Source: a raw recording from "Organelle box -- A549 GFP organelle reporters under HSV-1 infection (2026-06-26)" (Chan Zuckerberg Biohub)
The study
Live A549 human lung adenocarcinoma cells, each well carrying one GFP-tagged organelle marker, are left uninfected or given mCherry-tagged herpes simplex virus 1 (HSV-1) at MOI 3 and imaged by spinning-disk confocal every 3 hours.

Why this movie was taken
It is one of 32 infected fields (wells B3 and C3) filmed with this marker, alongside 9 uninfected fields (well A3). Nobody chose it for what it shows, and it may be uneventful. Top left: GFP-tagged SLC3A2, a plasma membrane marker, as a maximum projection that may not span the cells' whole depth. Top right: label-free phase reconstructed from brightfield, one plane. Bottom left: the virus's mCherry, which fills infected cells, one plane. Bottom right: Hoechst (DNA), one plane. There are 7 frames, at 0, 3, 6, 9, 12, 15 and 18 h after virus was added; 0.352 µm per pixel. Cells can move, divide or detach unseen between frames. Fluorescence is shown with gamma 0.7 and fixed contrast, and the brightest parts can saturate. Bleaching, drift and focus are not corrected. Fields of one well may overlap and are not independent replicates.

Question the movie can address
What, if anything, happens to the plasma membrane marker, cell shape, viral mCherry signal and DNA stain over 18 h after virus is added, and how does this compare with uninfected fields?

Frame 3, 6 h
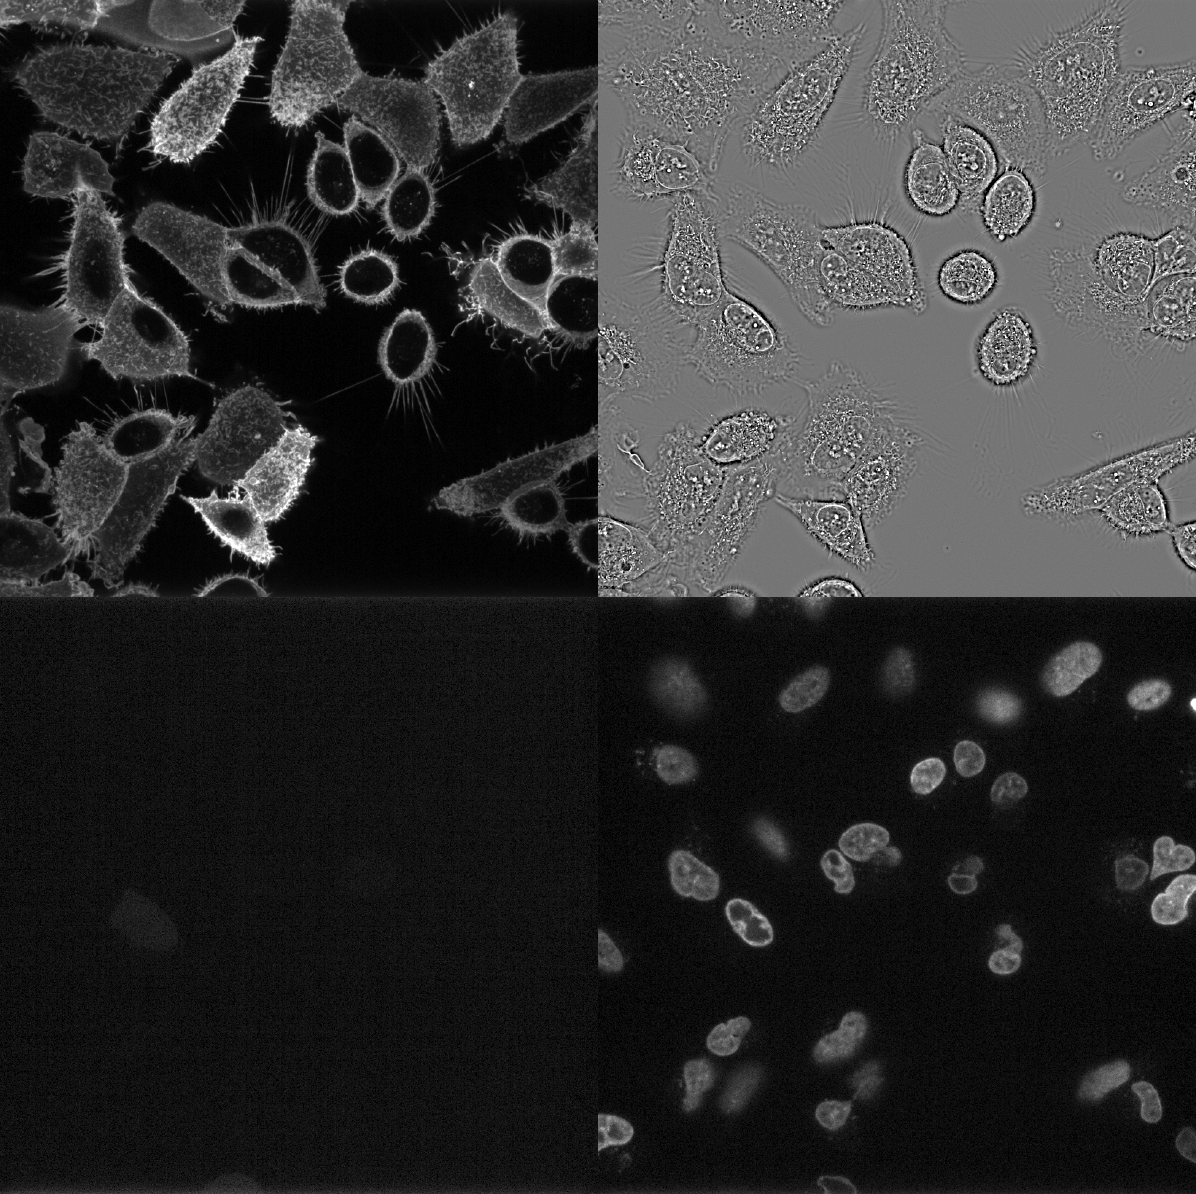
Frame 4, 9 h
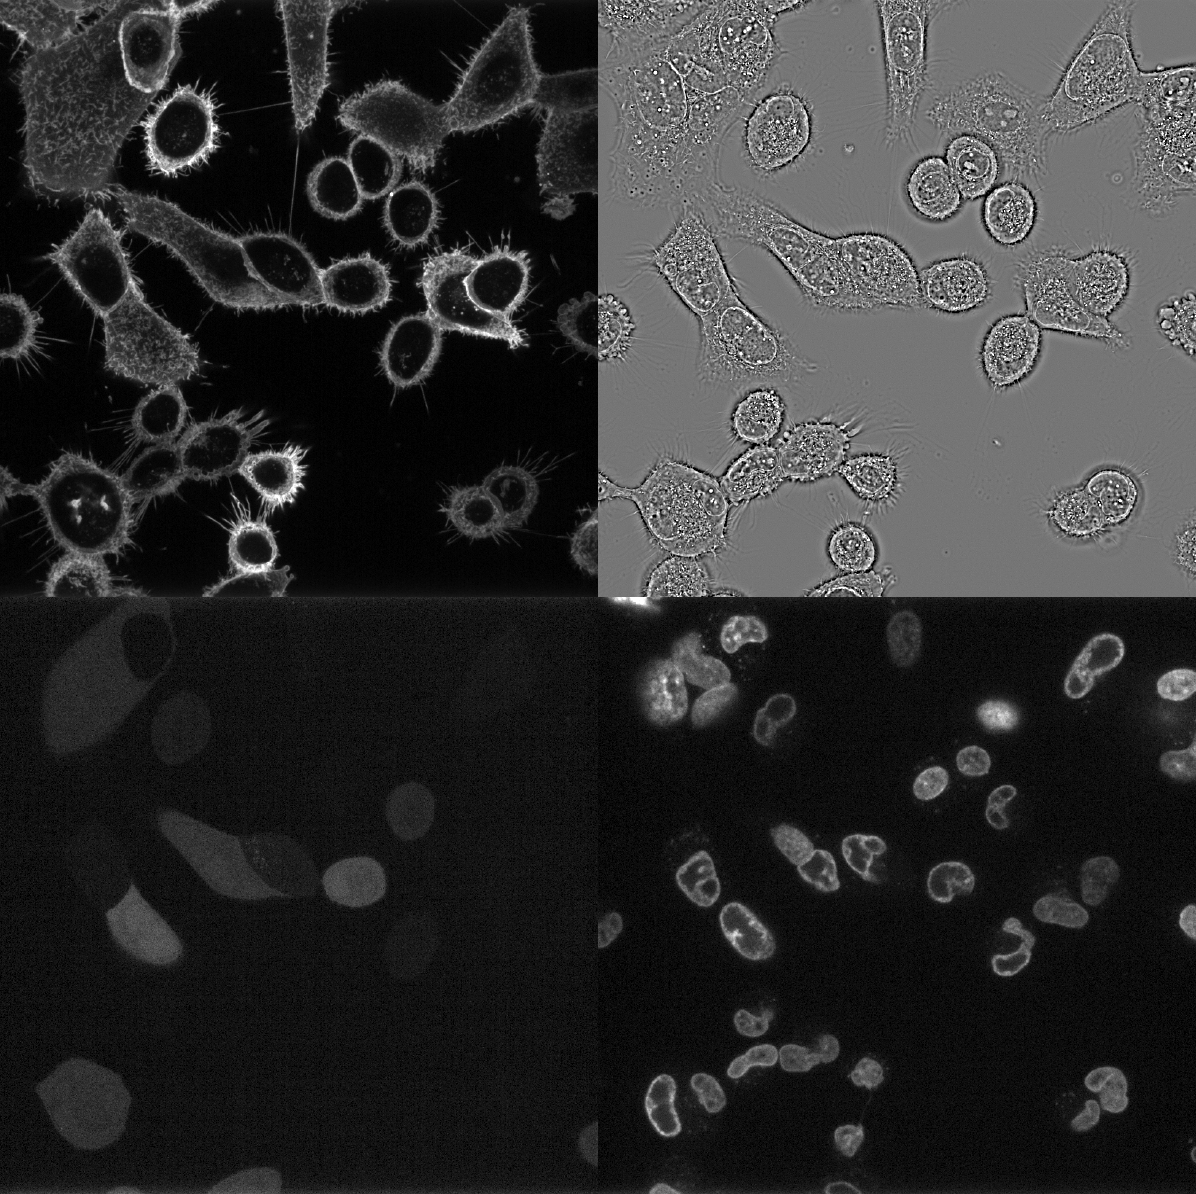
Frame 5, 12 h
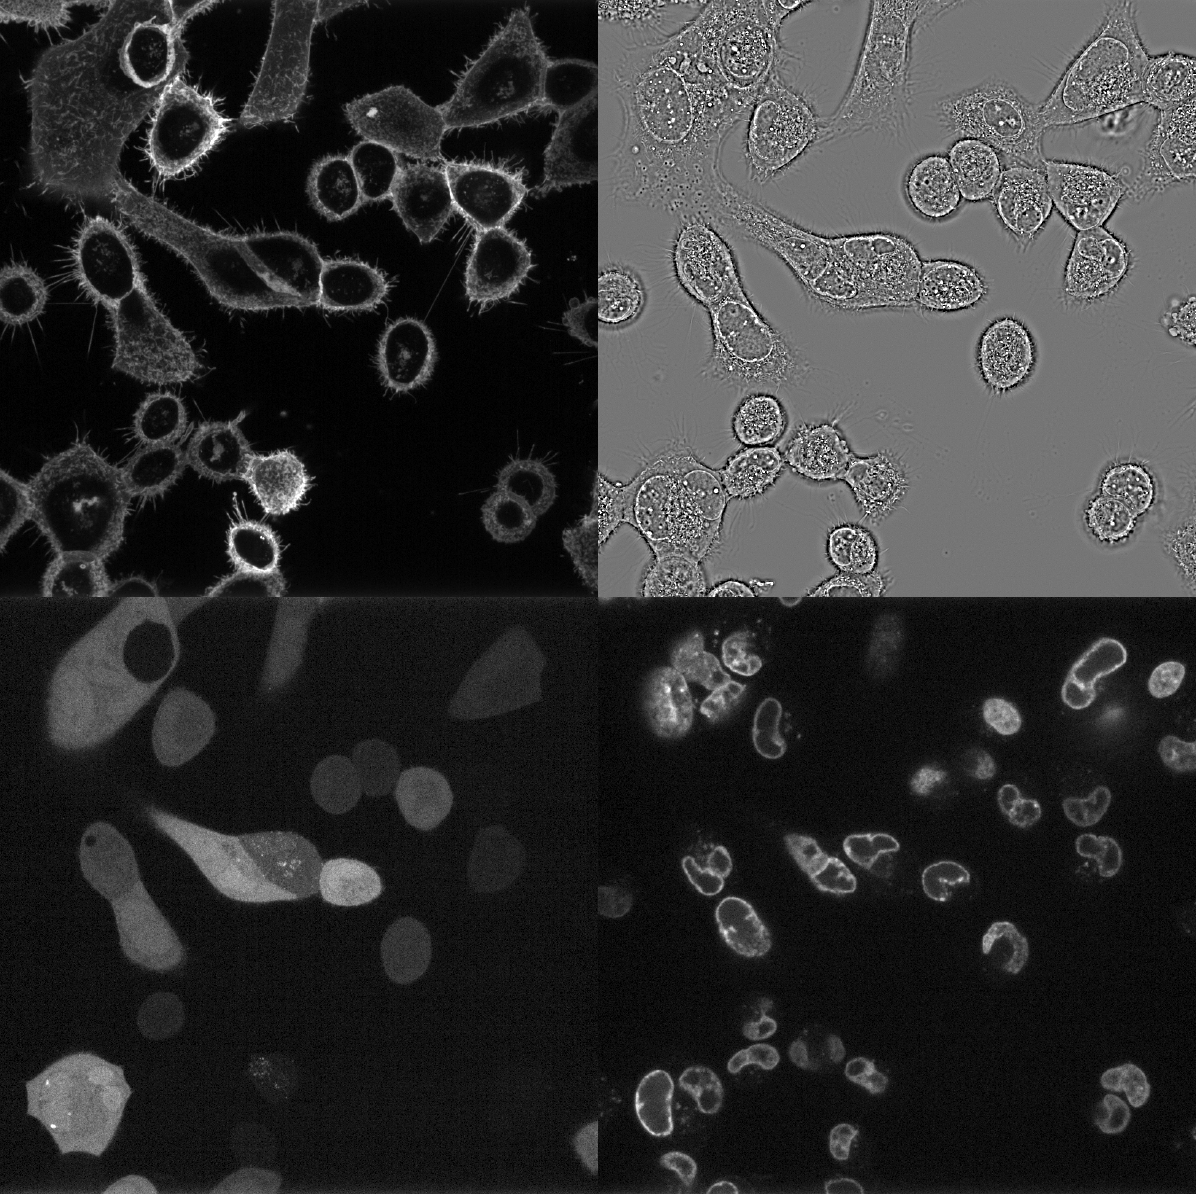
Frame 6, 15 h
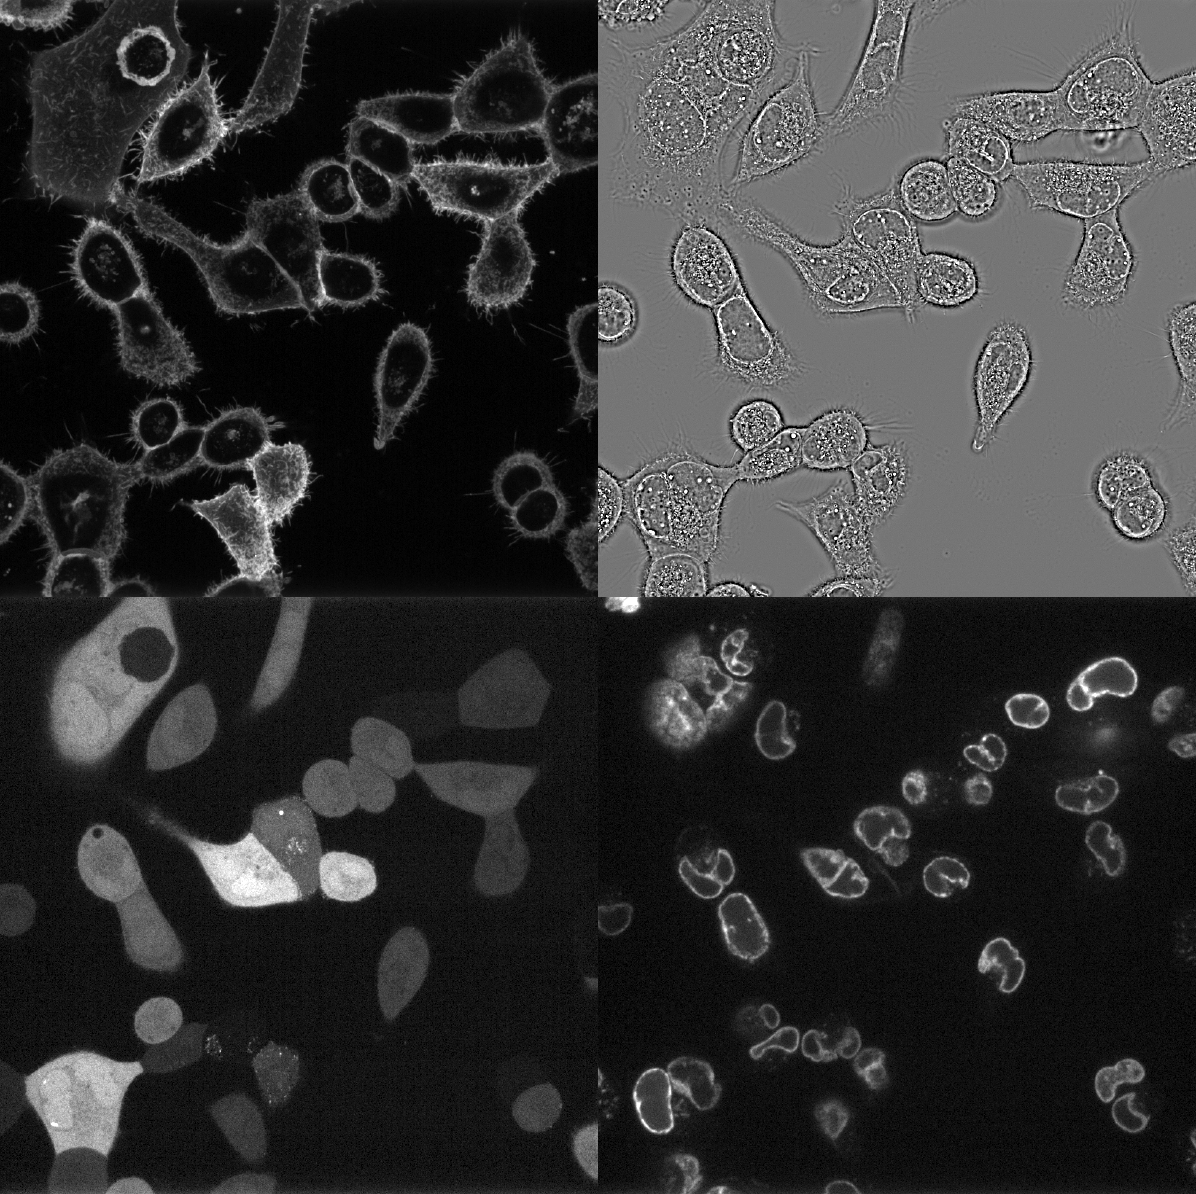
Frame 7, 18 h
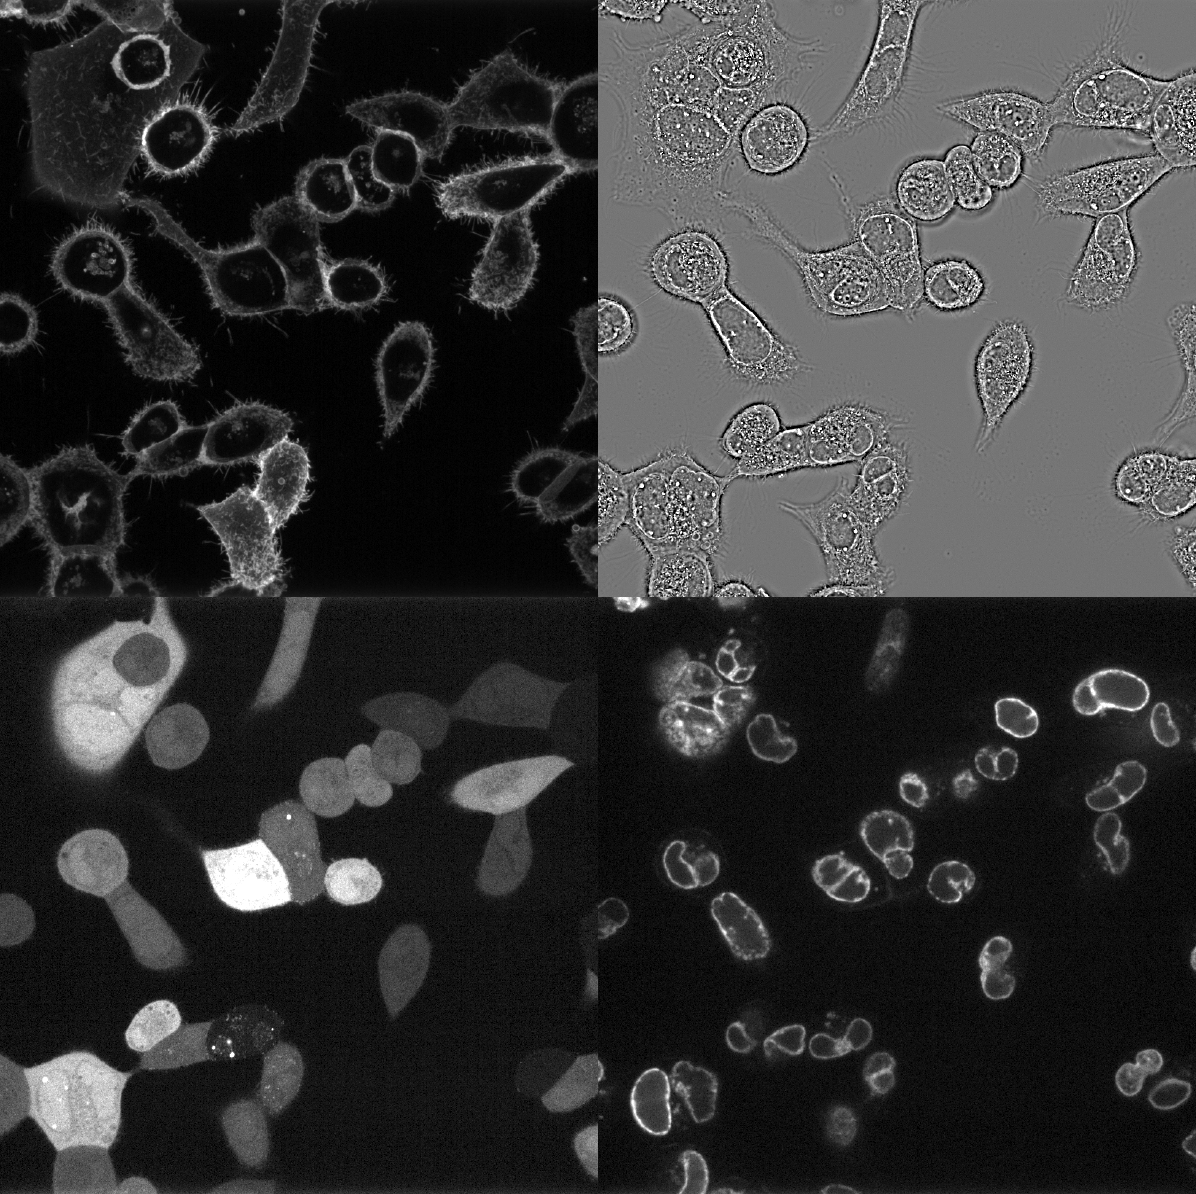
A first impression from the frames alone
Rounded cells re-spread while their viral reporter is rising. Seen: both bright-SLC3A2 cells are round or compact and covered with spikes at 9–12 h, then broad and in contact again at 15–18 h. Several other positive cells become angular or elongated over 12–15 h. Known: cytopathic rounding is usually described as progressive. Inference: early contraction may be a transient phase, followed by renewed adhesion or protrusion during later viral expression, perhaps as a viral kinase or actin programme changes. Recovery from a handling or inoculum shock is the main alternative.

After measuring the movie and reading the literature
Some herpes-infected cells round up, then flatten again
In four films of lung cells given herpes simplex virus, five hand-picked cells went from compact to spread while the virus's fluorescent reporter was rising, and three of them had been seen spread beforehand; how common this is, and whether the virus causes it, was not tested.

What could not be tested comes first. No unbiased fraction of re-spreading cells was obtained, no mock-inoculated control is documented, and no actin, adhesion or viral-mutant data exist here. The one population test, recovery of field coverage, came out negative in all four infected fields.

Cells infected with herpes simplex virus are usually described as rounding up. The first reader noticed a pair of bright SLC3A2 cells that reverse this, and the pixels bear it out. The pair covers 965 µm² at 6 h, 637 at 9 h, 689 at 12 h, then 1011 and 1050 at 15 and 18 h. They separate into compact, spiky bodies and come back as flat, touching cells. Single-plane phase shows the flattening too, which makes a pure effect of the GFP projection unlikely, although the basal footprint is not imaged directly. Their nuclei are uncondensed at 9–12 h, so this is not division. Viral mCherry is near background when they round and rises as they spread.

Of ten cells followed by hand in four infected fields, five clearly go from compact to spread, and only three of those were verified as spread beforehand: the pair and a multinucleate C3_6 cell (spread at 3 h, blebbing ball at 6 h, flat by 12 h). The other two are in B3_14 and C3_9. The teardrop changes modestly, one cell re-rounds by 18 h, two right-hand cells cannot be tracked confidently, and one C3_9 cell may have fused.

Two uninfected fields show no rounding wave, and their coverage rises from 0.53–0.59 to 0.94–0.98. Isolated control cells do round, some in mitosis, so a single round-then-spread event is not unique to infection.

I accept re-spreading of individual cells as seen, and early contraction as probably infection-associated. A regular re-spreading stage, or any viral kinase or actin programme, is untested. Ordinary fluctuation of loosely attached cells, or recovery from handling, explains the second step equally simply.

The closest result is vaccinia, where cells contract, bleb and respread as a viral protein declines (PMC5425256). For HSV-1, F-actin rises at 6 h and falls by 12 h (PMC13431605), and pUL7-pUL51 stabilises focal adhesions (PMC5215335); neither shows reversal in the passages read. What remains new is a handful of cells with another virus. A decisive test would track all cells every 10–15 min with mock-inoculated wells and an adhesion marker.

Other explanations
1. Ordinary motility or adhesion fluctuation of loosely attached cells, no viral stage for the second step (about 40%). For: asynchronous within one pair; one cell re-rounds; no field recovery. It can coexist with infection-associated contraction.
2. Handling or inoculum shock with slow recovery (about 30%). For: rounding starts at 3–6 h, before the reporter. Against: rounding increases to 9 h while uninfected fields spread. The record does not say whether A3 was mock-inoculated, so not excluded.
3. Mitosis (under 5% for the pair). Pair nuclei are uncondensed at 9–12 h. Nuclei of the other examples were not individually checked; C3_6 shows interphase nuclei in phase at 12 h.
4. Projection or focus (about 5–10%). The GFP projection may not span the cell and rings mean that the top lies outside it; phase and mCherry are single planes, so a basal footprint is not measured directly. Focus also changed early (nuclei blurred at 0 h, sharp by 9 h). Against: 9–15 h nuclei are similarly sharp, outlines enlarge and the pair regains contact, and phase changes independently. Three-hour sampling cannot produce a reversal but hides its speed.
5. Identity swap (about 3% for the pair; up to 30% for the right-hand cells).
6. Fusion or stretching: plausible for the C3_9 right-hand cell, so not counted.

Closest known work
Nearest: PMC5425256 (opened). Vaccinia makes HeLa and U-2 OS cells contract and bleb, maximal at about 3 h 40 min, after which infected cells respread as F11 falls. Same kind of sequence; different virus, cells and clock; quantified and with a mechanism. What is left as new is only the virus and cell: a few HSV-1-infected A549 cells.
PMC6249643 (opened): live holo-tomography. Vaccinia volume cycles, early rounding and late flattening; HSV-1 in HeLa at MOI 10 shows CPE from 8–10 h, surface roughening at 16 h and no volume oscillations; no re-spreading in the passages read.
PMC13431605 (opened): HSV-1 F-actin up at 6 h, down at 12–24 h, with US3 a key regulator; population actin, not re-spreading.
PMC5215335 (opened): HSV-1 pUL7-pUL51 stabilises focal adhesions and slows rounding; no reversal in the passages read.
PMC10317221 (opened): HSV-1 rounding CPE linked to late protein production in fibroblasts; no reversal in the passages read.
PMC5676043 (opened): single-cell HSV-1 time-lapse recording shape; no re-spreading in the passages read.

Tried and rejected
Automated segmentation of all cells merged or split touching cells, so there is no unbiased fraction. In a check most masks merged with neighbours; only isolated outlines are used. In a check the pair outlines caught only interiors, so a check is used for areas; the C3_6 outlines are minima, and the C3_9 right-hand cell was rejected (bad masks, possible fusion). Net field recovery was tested and not found. Mitosis was rejected for the pair on Hoechst. Searches found no HSV-1 paper reporting re-spreading; older, non-open papers could not be checked.

